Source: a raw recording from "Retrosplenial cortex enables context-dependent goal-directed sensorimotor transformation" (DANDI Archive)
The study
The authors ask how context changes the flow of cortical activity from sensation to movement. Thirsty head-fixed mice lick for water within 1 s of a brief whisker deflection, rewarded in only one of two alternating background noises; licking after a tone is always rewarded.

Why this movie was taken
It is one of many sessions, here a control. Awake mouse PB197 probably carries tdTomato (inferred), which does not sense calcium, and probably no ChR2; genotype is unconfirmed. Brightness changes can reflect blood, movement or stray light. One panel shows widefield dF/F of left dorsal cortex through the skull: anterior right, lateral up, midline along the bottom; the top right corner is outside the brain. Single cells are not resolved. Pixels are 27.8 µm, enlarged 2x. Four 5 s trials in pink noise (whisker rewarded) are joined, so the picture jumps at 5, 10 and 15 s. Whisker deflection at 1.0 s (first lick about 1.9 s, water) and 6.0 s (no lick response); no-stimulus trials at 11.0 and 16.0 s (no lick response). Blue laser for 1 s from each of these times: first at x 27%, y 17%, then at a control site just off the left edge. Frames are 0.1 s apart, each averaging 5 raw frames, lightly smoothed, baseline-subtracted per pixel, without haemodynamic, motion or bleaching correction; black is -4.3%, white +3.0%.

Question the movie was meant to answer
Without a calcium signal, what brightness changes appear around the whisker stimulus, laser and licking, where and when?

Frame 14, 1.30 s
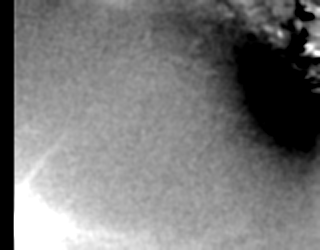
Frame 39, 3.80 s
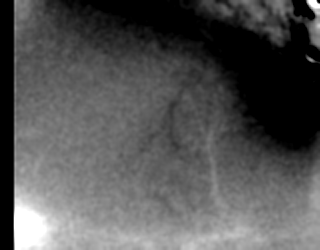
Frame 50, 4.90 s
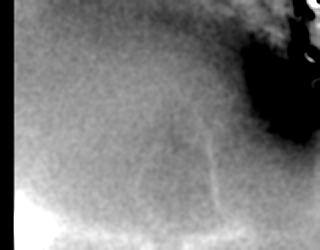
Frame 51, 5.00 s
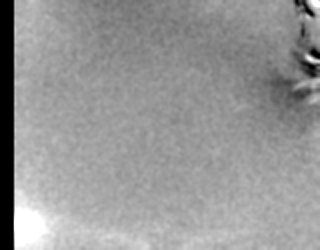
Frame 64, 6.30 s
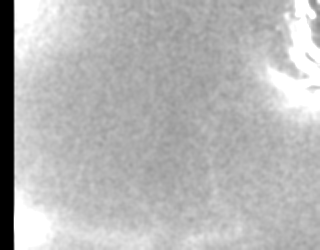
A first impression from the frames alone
After the lick, a probable surface artery darkens and the tissue between two veins dims with it. Frames show a branching line darkening smoothly from about 2.8 s to 3.9 s, then fading by 4.9 s. A diffuse dim zone medial to it (3.8 to 4.9 s) lies roughly between the bright vein and a fainter parallel vein and outlasts the peak of the line. Active cortex normally dilates arterioles, and haemoglobin absorbs light. I infer a local rise in blood volume in presumed motor cortex, distinct from the 2% fall over most of cortex. In a calcium movie this zone would look like focal suppression of motor cortex after licking.

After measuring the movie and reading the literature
Brain artery darkens seconds after a mouse licks
In one mouse whose fluorescence should not report nerve-cell activity, a surface artery and the nearby cortex grew slightly darker two to four seconds after each of four licking trials and after one episode without a recorded lick response, most likely because they filled with more light-absorbing blood.

Vessel width, reflectance and body movement were not measured, so blood volume and its trigger are inferred. What is seen is narrower: in one mouse, PB197, an artery-shaped line and adjacent tissue darkened in 5 of 5 events (four lick trials and one episode without a recorded lick response) and in 0 of 4 no-lick trials of the two laser movies.

Active cortex normally widens its arteries, and haemoglobin absorbs the 563 nm light used here (wavelength). In this movie a branching line deepens from 2.6-2.8 s to about -0.5% against its surroundings at 3.8 s and is still -0.4% when the trial ends. It has one phase and does not shift, so sideways motion of a vessel is unlikely. A mask drawn from another session of the mouse finds the same line, outside every displaced-mask value.

The tissue between the veins also dims. My first comparison, with tissue behind only, was confounded by a light gradient beginning at 1.3 s. With tissue on both sides, the difference is slightly positive until 2.4 s and then falls to -0.3 to -0.4%; excluding visible small vessels hardly changes it. Distant cortex dims about 2%, but frames elsewhere in the movie at the same global level show no artery or zone dimming.

Across the two laser movies of PB197, all four lick trials show both signals (artery -0.13 to -0.39, zone -0.19 to -0.45) and none of four no-lick trials does. Trials share sessions, and windows were chosen after viewing. The third movie has the largest event, without a laser or recorded lick response, so licking may not be required; movement there is inferred from brightness transients.

Other mice weaken generality. In PB195 I saw no dark tree; the zone fell in 2 of 2 lick trials and 0 of 6 no-lick trials, with unregistered boxes. PB185 was inconsistent.

From the laser grid I infer a zone about 1.3 mm from the midline, nearer limb sensorimotor than frontal licking cortex. This would fit published running-evoked blood-volume rises in limb but not frontal cortex. Early bright veins before dark arteries resemble a reported vascular sequence, but focus could contribute.

The source passages I read do not discuss this and focus on the first 120 ms, before this signal. Blood-driven changes in calcium-blind fluorescence are published. This is a new instance of a known kind: a caution for reading seconds-long dips, not a challenge to the early-window result. Green reflectance, body video and more tdTomato mice would settle it.

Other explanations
1. Sideways motion of a static vessel: predicts a bright-dark pair and moving centre; neither seen in main. About 4%.
2. Focus, height or pressure change from movement: plausible for the dark rim, posterior glow and early vein brightening (from 1.2 s). Does not readily give artery darkening that starts at 2.6-2.8 s while veins are bright. About 8% for artery and zone. No focus measurement exists.
3. Global dimming or an additive light change: matched-level and regression tests go against it. In quiet frames artery and zone do correlate with distant cortex (r 0.05 to 0.48), so a small share is real. About 5%.
4. Broad light gradient mistaken for a zone: true of the one-sided comparison; two-sided bracketing lowers it, but a curved gradient remains possible. About 10% for the zone, less for the line.
5. Zone is only unresolved small surface arteries, not capillary bed: about 30%; still a blood signal. Visible branches excluded.
6. Laser: rec_16214331 has none, and two rec_16214341 lick trials used the off-brain site. About 2%.
7. Calcium suppression, if the marker is misidentified: about 3%; the line shape argues against it for the artery.
Vein brightening (loss of deoxyhaemoglobin, less venous blood, or focus) is unresolved.

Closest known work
Nearest: PMC12119086 (opened, passages). GFP fluorescence in awake mouse V1 and ACC changes about 1% with locomotion and stimuli and varies inversely with vessel cross-section. Same: calcium-independent fluorescence changes from blood in behaving mice. Left as new: only the particular case, a fixed artery and adjacent patch in red-fluorophore widefield during a licking task.
PMC6893036 (opened, passages): running raises blood volume in limb cortex but not frontal cortex; 530 nm reflectance. Compatible with my placement of the zone.
PMC11931294 (opened, passages): on running a draining vein loses haemoglobin first (about 1 s), then arteries gain it (about 2 s). Similar order here; reflectance, barrel region.
PMC8802326 (opened, passages): review; facial and body fidgets drive haemodynamic signals and arterial dilation.
PMC7481125 (abstract only): stimulus-evoked retrograde pial dilation.

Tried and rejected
One-sided zone comparison: rejected, light gradient. Zone minus distant lateral cortex: too noisy, no-lick range -0.37 to +0.58. Zone outlasting the artery: minima 4.7 and 3.7 s in main, but lag is 0-0.1 s across three movies, and onset order differs between movies. Zone stays -0.15 to -0.20 through trial 2 of main, a slow offset not explained; within-trial change there is -0.01. Fast recovery at 5.0 s: rejected, trial gap. Map similarity across PB197 movies (r 0.75-0.84): not used as proof, because shared optics and baseline also give similarity; PB195 maps (0.27, 0.47) are edge-dominated and PB185 is -0.20. Absolute levels in rec_16214341 made the artery look clear in one lick trial only; same-trial baselines give a fall in three of three.
COULD PROCESSING MAKE IT? Percentile subtraction is one constant per pixel and cancels in every change reported. Averaging 5 raw frames and 0.8 px smoothing cannot make a delayed artery-shaped signal. Joining trials makes the jump at 5 s. Display clipping affects none of the measured regions in main and under 1% in rec_16214341. Selection of excerpts was not mine and may favour striking events.

